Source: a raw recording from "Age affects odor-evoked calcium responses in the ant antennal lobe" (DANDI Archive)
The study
The authors image the antennal lobe of living clonal raider ants (Ooceraea biroi) by volumetric two-photon microscopy and ask whether odour coding differs between nurse-like ants about two weeks old and forager-like ants about two months old. Ants receive five general odorants, two alarm pheromones or paraffin oil solvent; odours are at 3% or 48%.

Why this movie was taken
It is one trial of many, in a 61-day-old worker given 48% 3-hexanone, a general odorant, triggered from 2.4 to 7.4 s. GCaMP6s in Orco-positive olfactory sensory axons reports calcium in glomeruli. Right antennal lobe; up is lateral, right is anterior, though the picture may be rotated or mirrored. Top row: mean of 4 planes 25-70 µm deep; bottom: mean of 4 planes 85-130 µm deep. Left: fluorescence, contrast set separately for each row. Right: dF/F against the first 3 volumes (dark grey none, brighter a rise, darker a fall). 40 volumes, 1.21 s apart, 0 to 47.18 s; 0.385 µm per pixel. Only 8 of 33 planes are used, so other glomeruli are missed. Planes are aligned in x and y only: depth shifts can give flicker or lobe-wide mottling, and bleaching can give slow dimming.

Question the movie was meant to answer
Does calcium in the antennal lobe change around the odour presentation, and if so where, when and in which direction?

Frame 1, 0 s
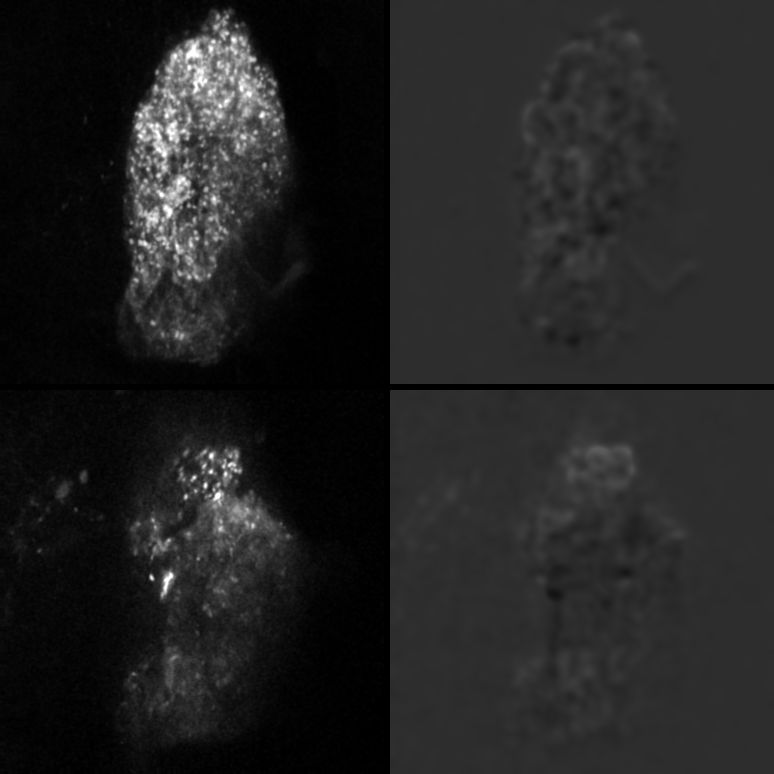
The antennal lobe is the ant's first olfactory relay, and here we see only its input side. Olfactory sensory neurons in the antenna send axons into it, and those expressing the same receptor generally converge on one glomerulus, where they contact projection neurons and local interneurons. Odorant receptors form cation channels with Orco, so a binding odorant depolarises the neuron, spikes reach its terminals and calcium enters; GCaMP6s reports that entry, rising within a second or so and decaying more slowly. Clonal raider ants have about 500 glomeruli, so the test is which of them 3-hexanone, a general odorant, recruits in this forager-aged worker, and whether any are suppressed.

The lobe is now at rest, before the 2.4 s trigger. Labelled terminals pack the shallower planes as dense puncta, while in the deeper planes the brightest ones sit in a lateral cluster and a few spots along one edge, around a dimmer interior. Resting brightness reflects axon density and GCaMP level as well as calcium, so it does not mark active glomeruli. The dF/F is nearly flat; the lateral deep cluster is slightly raised, but this volume belongs to its own baseline, so a small depth shift or spontaneous activity is likelier than an odour response.

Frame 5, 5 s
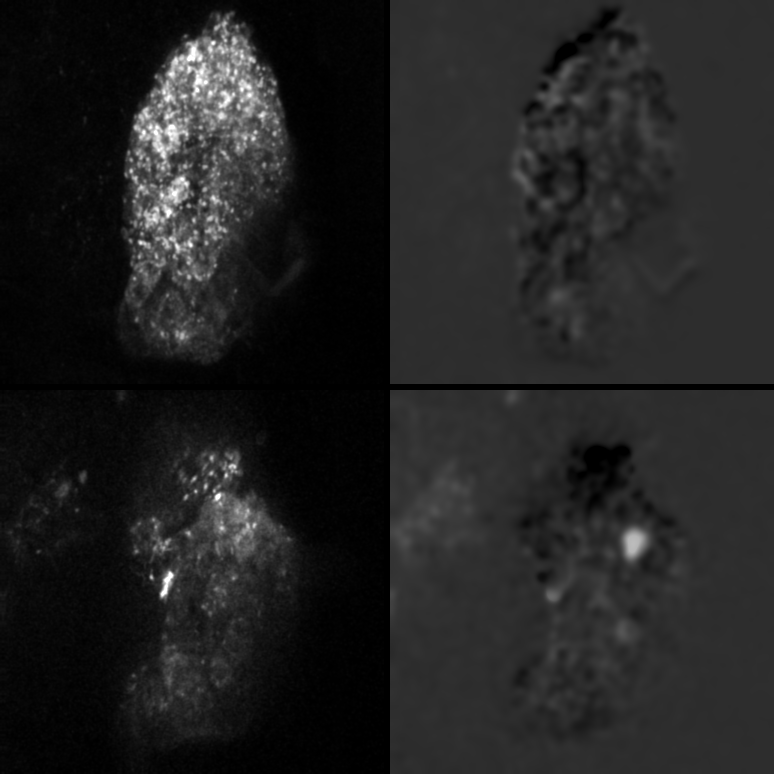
The odour has now reached the antenna, and sensory axons in one small part of the lobe are responding. In the deeper planes, a compact patch on the anterior side, medial to the lateral cluster, shows a strong GCaMP6s rise. It is absent at about 3.6 s and clear one volume later, some 2.4 s after the trigger; odour delivery, transduction and the sensor's rise probably share that delay. A patch this discrete fits one glomerulus, or a few neighbours, whose receptor binds 3-hexanone, with calcium entering terminals as spikes arrive. A fainter rise further medial may be a second, weakly driven glomerulus.

The shallower planes show no comparable focal rise. The lateral cluster darkens sharply, but it also flickered both ways before. Because the shallow lobe's margin darkens and tissue outside the lobe brightens in the same volume, a small depth shift is likelier than suppression, though this volume alone cannot exclude it.

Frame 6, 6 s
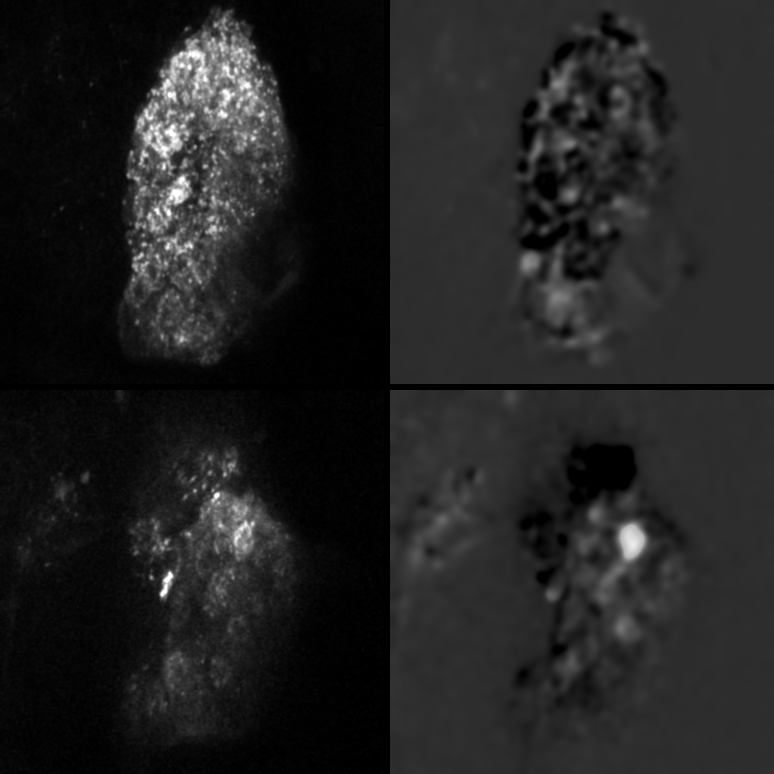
The responding sensory axons are still gaining calcium while the odour is on, and more inputs are joining. The deep anterior glomerulus doubles its dF/F to about +170% and now stands out in the fluorescence itself, so spikes are probably still driving calcium entry faster than the terminals clear it, with GCaMP6s lagging slightly behind. The medial patch, faint at 5 s, is stronger in the same place, which supports a second, weakly driven glomerulus. A narrow streak from the main glomerulus toward the posterior-medial interior, and other faint deep patches, begin to brighten. The same places brighten at the same stage in another 48% 3-hexanone trial of this ant and not in its ethanol trial, so most are probably weakly activated glomeruli rather than an axon bundle or an edge exposed by movement.

Movement is clearly larger in this volume. The lateral cluster and posterior edge darken further and the shallow lobe becomes mottled in both directions, which points to a depth shift, so I would not read the darkening as suppression. The new medial rises in the shallow planes are mixed with that mottling, but they too sit where the other 3-hexanone trial responds, so some are probably real.

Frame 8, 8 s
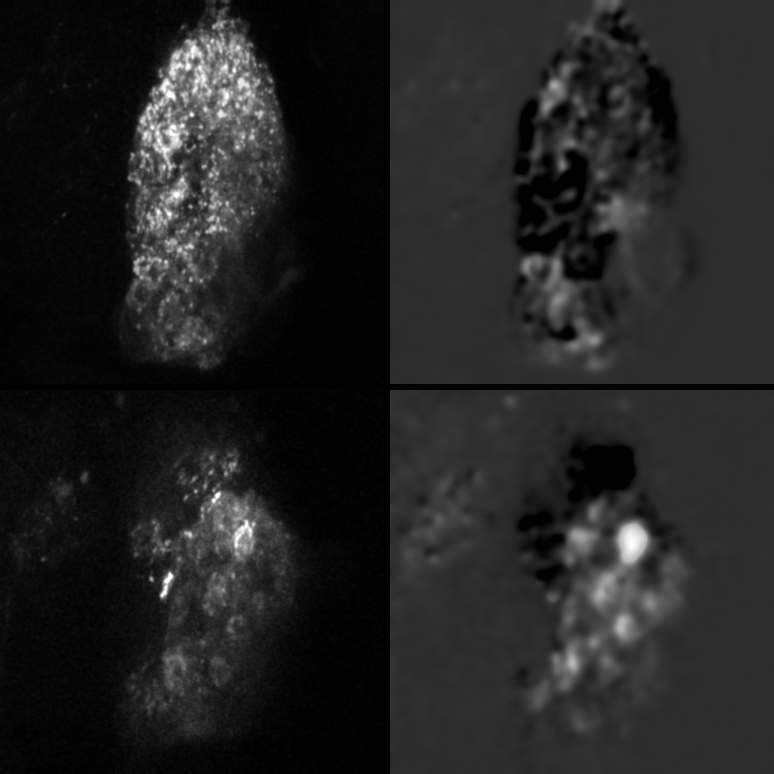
The main responding sensory axons are still gaining calcium about a second after the odour command ended at 7.4 s, and many other axons in the deep medial half of the lobe have joined more weakly. The deep anterior glomerulus exceeds +200%, with a slightly broader patch. Given the onset delay, odour may still be reaching the antenna, and slow GCaMP6s decay would also sustain the signal.

Between 7 and 8 s the weaker rises spread through much of the deep interior, to about +60% in the clearest patches, and the medial patch strengthens in place. The streak resolves into separate patches, as expected for several glomeruli. The tissue shift is greatest at 7 s and already easing at 8 s, yet the rises grow, and they match the places this ant recruits in another 48% 3-hexanone trial but not in its ethanol trial. Most are therefore probably weak activation of other receptors by a strong dose. Ring-like glomeruli sharpen in fluorescence; calcium in axons ending mainly at the glomerular rim, as in honeybees (PMC4148592), could produce this, and movement may add to it. The lateral cluster and posterior shallow lobe stay dark, best explained by the depth shift.

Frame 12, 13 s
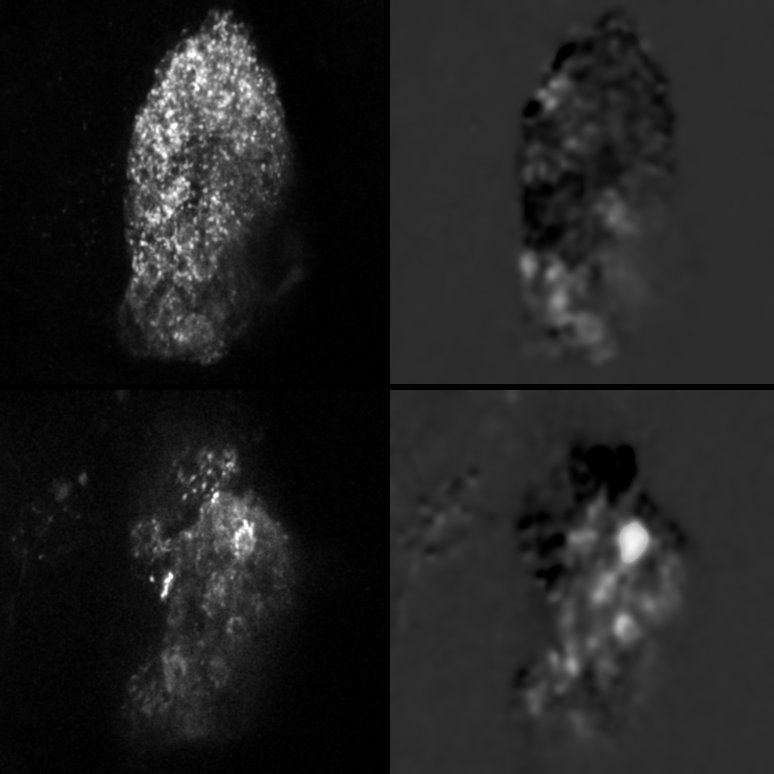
The main responding glomerulus reaches its highest calcium at about 10 to 12 s and is just starting down at 13 s, nearly 6 s after the odour command ended. Its dF/F stays near +225%, close to the display ceiling, then slips to about +205%, with the raw fluorescence falling too. GCaMP6s decay alone would probably have lowered the signal sooner, so continued firing is likely, perhaps from 3-hexanone lingering on the antenna at this strong dose; slow calcium clearance could add to it.

The medial deep patch gains a little more, peaking at about +70% near 11 to 12 s, while the weaker interior rises already fade. Over the same volumes the shallow lobe's dark mottling softens as the tissue settles, almost back to its starting depth at 12 s. The deep signals remain through that settling, which argues that both focal responses, and most of the weaker ones, are real. Shallow medial patches also become clearer by 10 s and hold, as they do in another 3-hexanone trial of this ant, so weak responses there are likely. The lateral deep cluster remains dark but breaks up slightly; the realignment is incomplete, and suppression remains unproven.

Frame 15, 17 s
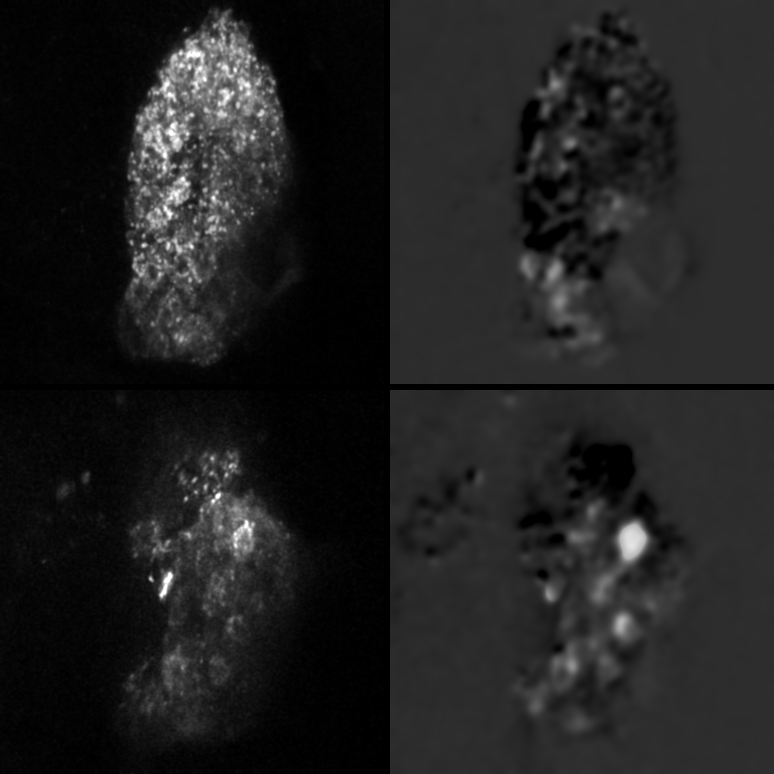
The main responding sensory axons are now losing calcium, about 10 s after the odour command ended. The deep anterior glomerulus falls from its peak near +225% to about +165% by 17 s, and its raw fluorescence dims with it. That is far slower than GCaMP6s would probably decay on its own, so prolonged but waning firing, or slow calcium clearance, remains likely. A bright rim around a dimmer core in fluorescence fits axons terminating mainly at this glomerulus's edge.

The medial deep patch persists in place and has lost less, further supporting a second response. The weaker interior rises, including those near the anterior margin, keep fading smoothly, to about half their peak, as expected if weakly driven receptors fall silent first.

Movement returns by 17 s: fine dark and bright mottling sharpens across the shallow lobe, and a bright spot appears beside a dark one at the deep posterior edge. The shallow medial rises are broken up by this mottling but hold their level, so they remain likely weak responses. The lateral cluster stays dark, with suppression still unproven.

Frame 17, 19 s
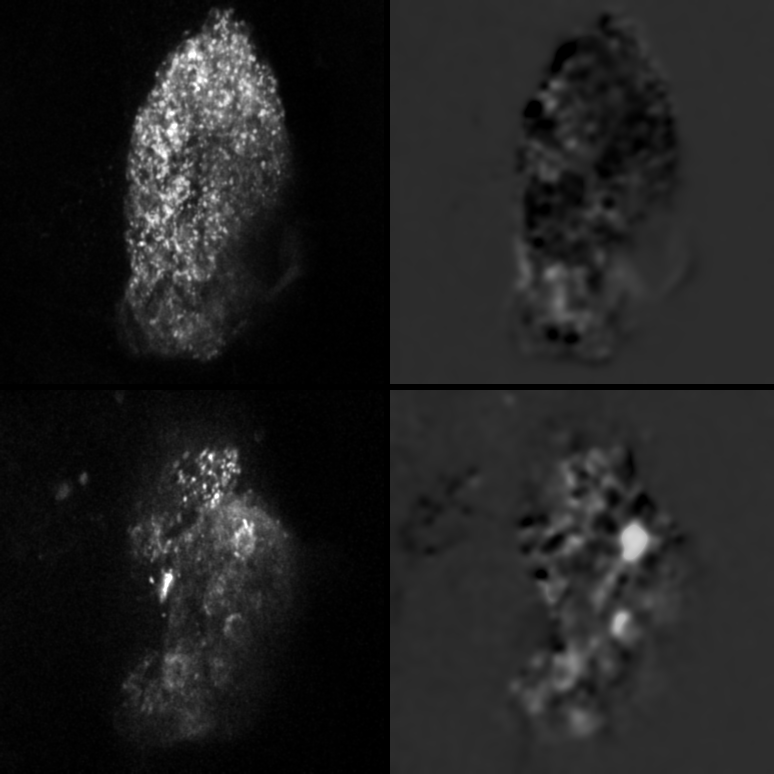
The two strongest responses survive while the tissue shifts back toward its starting depth, so they are very probably real calcium signals in sensory axons. From 18 to 19 s, the lateral deep cluster goes from almost uniformly dark to a fine mix of rises and falls, and its bright puncta return in fluorescence. The shallow posterior lobe loses much of its dark mottling in the same volume. Such abrupt, simultaneous recovery at two depths fits movement, so the lateral cluster's long darkening was probably mostly lost axon signal, not odour-evoked suppression.

The deep anterior glomerulus is still raised by about 140% nearly 12 s after the odour command ended, roughly six-tenths of its peak, consistent with waning firing or slow calcium clearance. The medial patch narrows but stays close to its peak beside a curved rim, supporting a second responding glomerulus. Weak interior rises near the main glomerulus shrink on realignment, continuing a fade that began several volumes earlier, so they are probably weak responses ending, with movement sharpening their edges; those in the deep medial lobe persist at a lower level.

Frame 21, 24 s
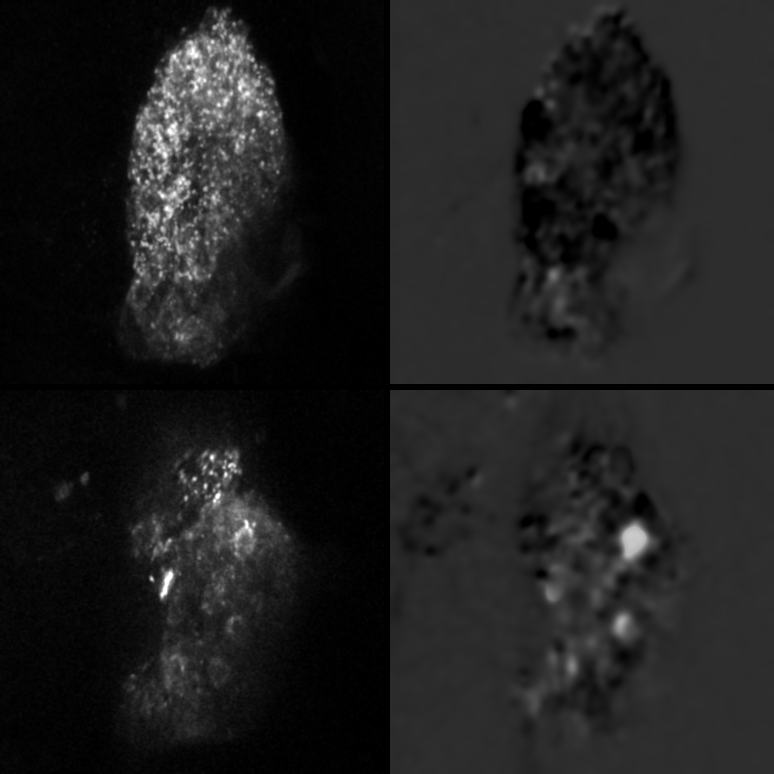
Both responding glomeruli are now losing calcium, nearly 17 s after the odour command ended. The deep anterior glomerulus falls from about +140% to +115%, half its peak, although its patch only shrinks slightly on the display. The medial glomerulus holds near its peak to 22 s, then dims by about a quarter by 24 s. It has therefore kept a larger share of its peak than the main one. Slowly waning firing as odour clears, or slow calcium clearance, would explain both, and this difference is too small to show which receptor binds 3-hexanone more tightly.

The weak deep medial rises also keep fading, as expected for weakly driven inputs ending first. The lateral cluster darkens abruptly by 21 s, then partly recovers, again favouring movement over suppression. A streak beside the main glomerulus is sharp at 22 s, alongside similar streaks elsewhere, so at this point it is probably accentuated by shifted edges. The shallow lobe shows no response as strong as these two, and its weak medial rises are nearly gone.

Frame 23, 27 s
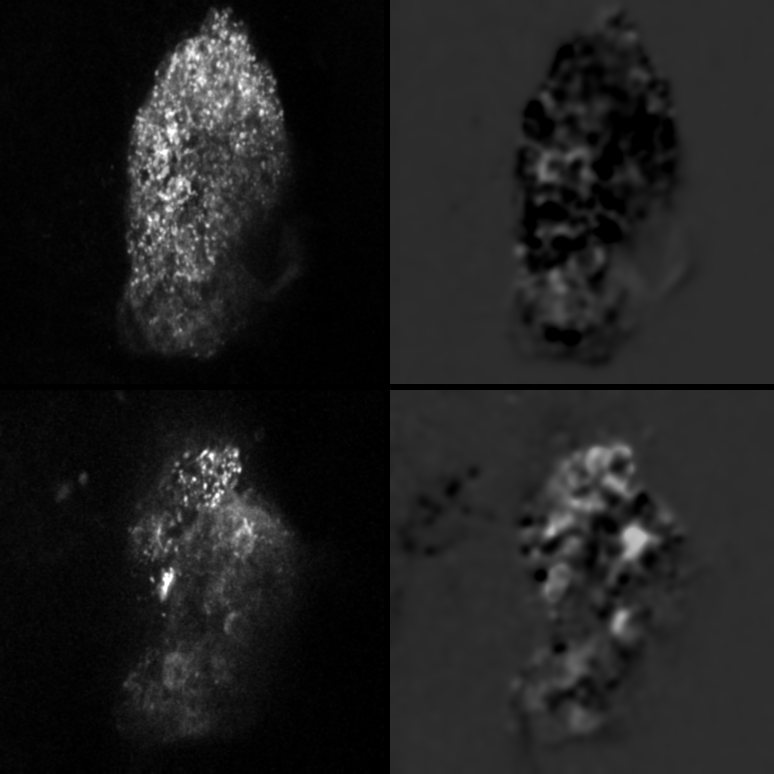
Sensory axons in the two responding glomeruli still hold raised calcium, almost 20 s after the odour command ended, while the tissue around them shifts again. The deep anterior glomerulus continues its slow decline to about +107% at 25 s. By 27 s its dF/F patch is smaller and more angular, at about +85%, and its fluorescent rim is less distinct. Because this sharper step coincides with movement, I would not yet call it calcium decay. The medial glomerulus dims only a little further by 25 s, then narrows to a crescent but stays bright.

The lateral deep cluster turns almost uniformly dark at 25 s, then rises above baseline at 27 s as its bright puncta return and the shallow lobe's mottling coarsens. Such a swift reversal across many terminals best fits dense axons moving out of and back into the sampled planes, arguing against both suppression and a late odour response there.

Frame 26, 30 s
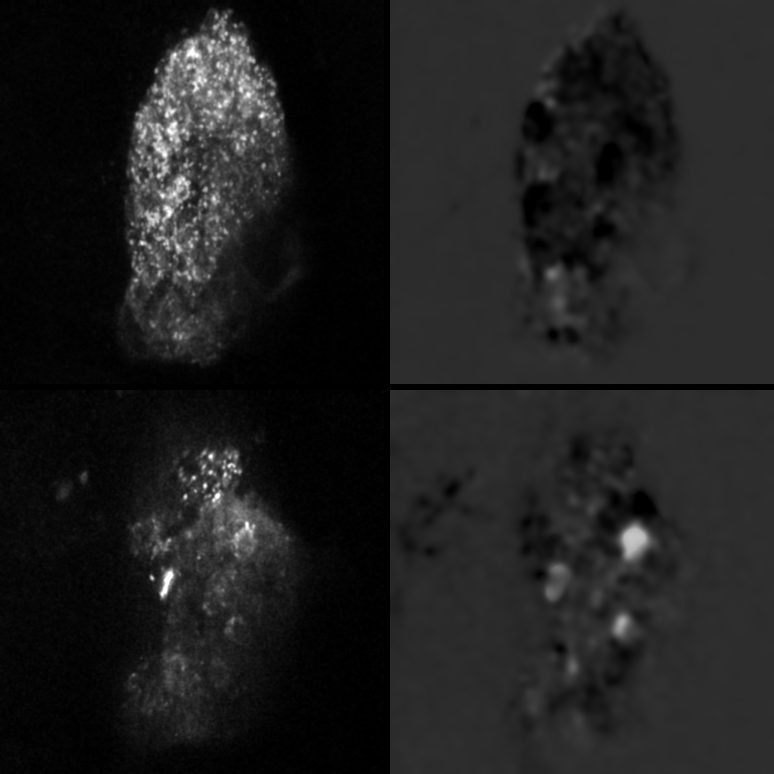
The sensory axons of the main glomerulus still hold raised calcium almost 23 s after the odour command ended, at about +100%, a little under half the peak. As the tissue settles, its dF/F patch becomes rounder and recovers some signal, so the abrupt part of the shrinkage at 27 s was mostly movement on top of a slow decay. The medial glomerulus likewise turns from a crescent into a compact patch and stays raised, still weaker than the main one.

Around them, the weak deep rises have almost gone and the lateral cluster returns close to baseline, with small rises and falls, which again argues against a late response there. An oval rise at the deep posterior edge outlasts this settling. It overlies the brightest resting structure, where a slight displacement would leave a large residual, and a similar late rise appears there when this ant is given ethanol, so a third 3-hexanone response is unlikely.

A dark patch just lateral to the main glomerulus also persists, as do several discrete ones in the shallow lobe. Local suppression is possible, but incomplete realignment is likelier, since the patch beside the main glomerulus brightens in another 3-hexanone trial of this ant; bleaching may add to the shallow dimming.

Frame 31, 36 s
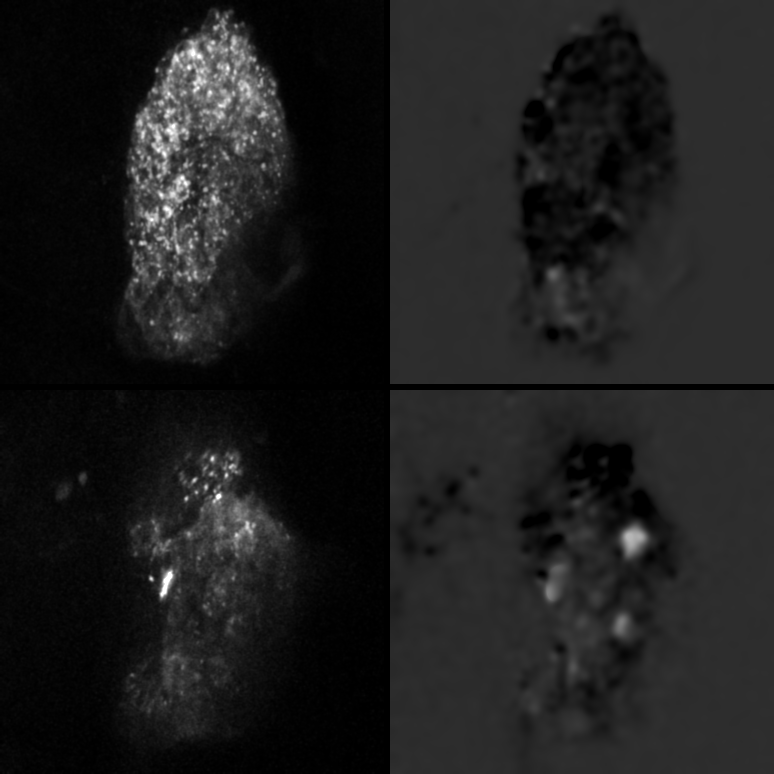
Calcium in the responding sensory axons is draining away slowly in both glomeruli, almost 29 s after the odour command ended. The main glomerulus falls from about +100% to +65% between 30 and 36 s; its patch shrinks and its fluorescent rim blurs. The medial glomerulus falls from about +40% to +25% over the same volumes, nearly the same proportion. Movement coincides with the sharpest step, at about 34 s, but both signals have been falling through shifts in either direction, so true decay, as firing wanes or terminals clear calcium, is likely in both.

The lateral cluster rises slightly at 31 to 33 s, then turns almost uniformly dark by 35 s as the shallow lobe's mottling changes from coarse to diffuse. This repeats the earlier swings without a new stimulus, again favouring dense axons leaving the sampled planes over suppression. The oval at the deep posterior edge fades, then lengthens at 34 s with these shifts, so a third response there looks still less likely.

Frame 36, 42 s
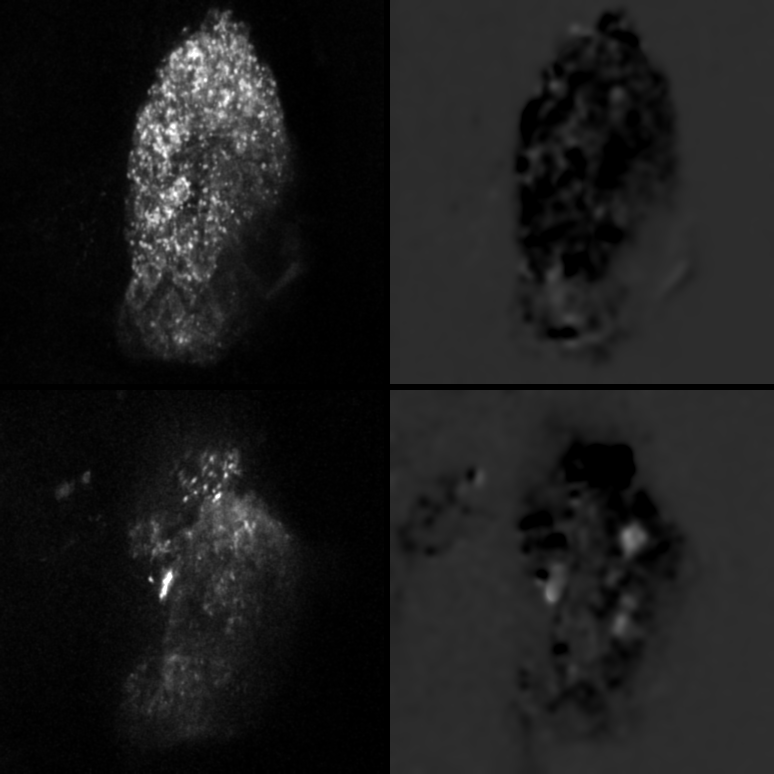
Calcium continues to fall in the sensory axons of the main glomerulus, almost 35 s after the odour command ended. Its dF/F more than halves, from about +65% to +28%, and the patch shrinks; this extends the decline under way since about 13 s. The medial glomerulus weakens by about 40 s, then stays faintly raised. A decline this slow probably reflects waning firing as residual 3-hexanone clears, with terminals pumping calcium out, rather than GCaMP6s decay alone.

Movement or bleaching may still exaggerate the drop: the lateral cluster partly recovers at 38 s, then goes uniformly dark, and the shallow mottling peaks at 41 s before easing. Much of the deep interior also slips to or below baseline. The weak patch just lateral to the medial glomerulus appears during this shift, so it is unlikely to be a late response. The posterior-edge oval narrows beside a dark spot, as expected for a displaced bright structure, further weakening the case for a third response.

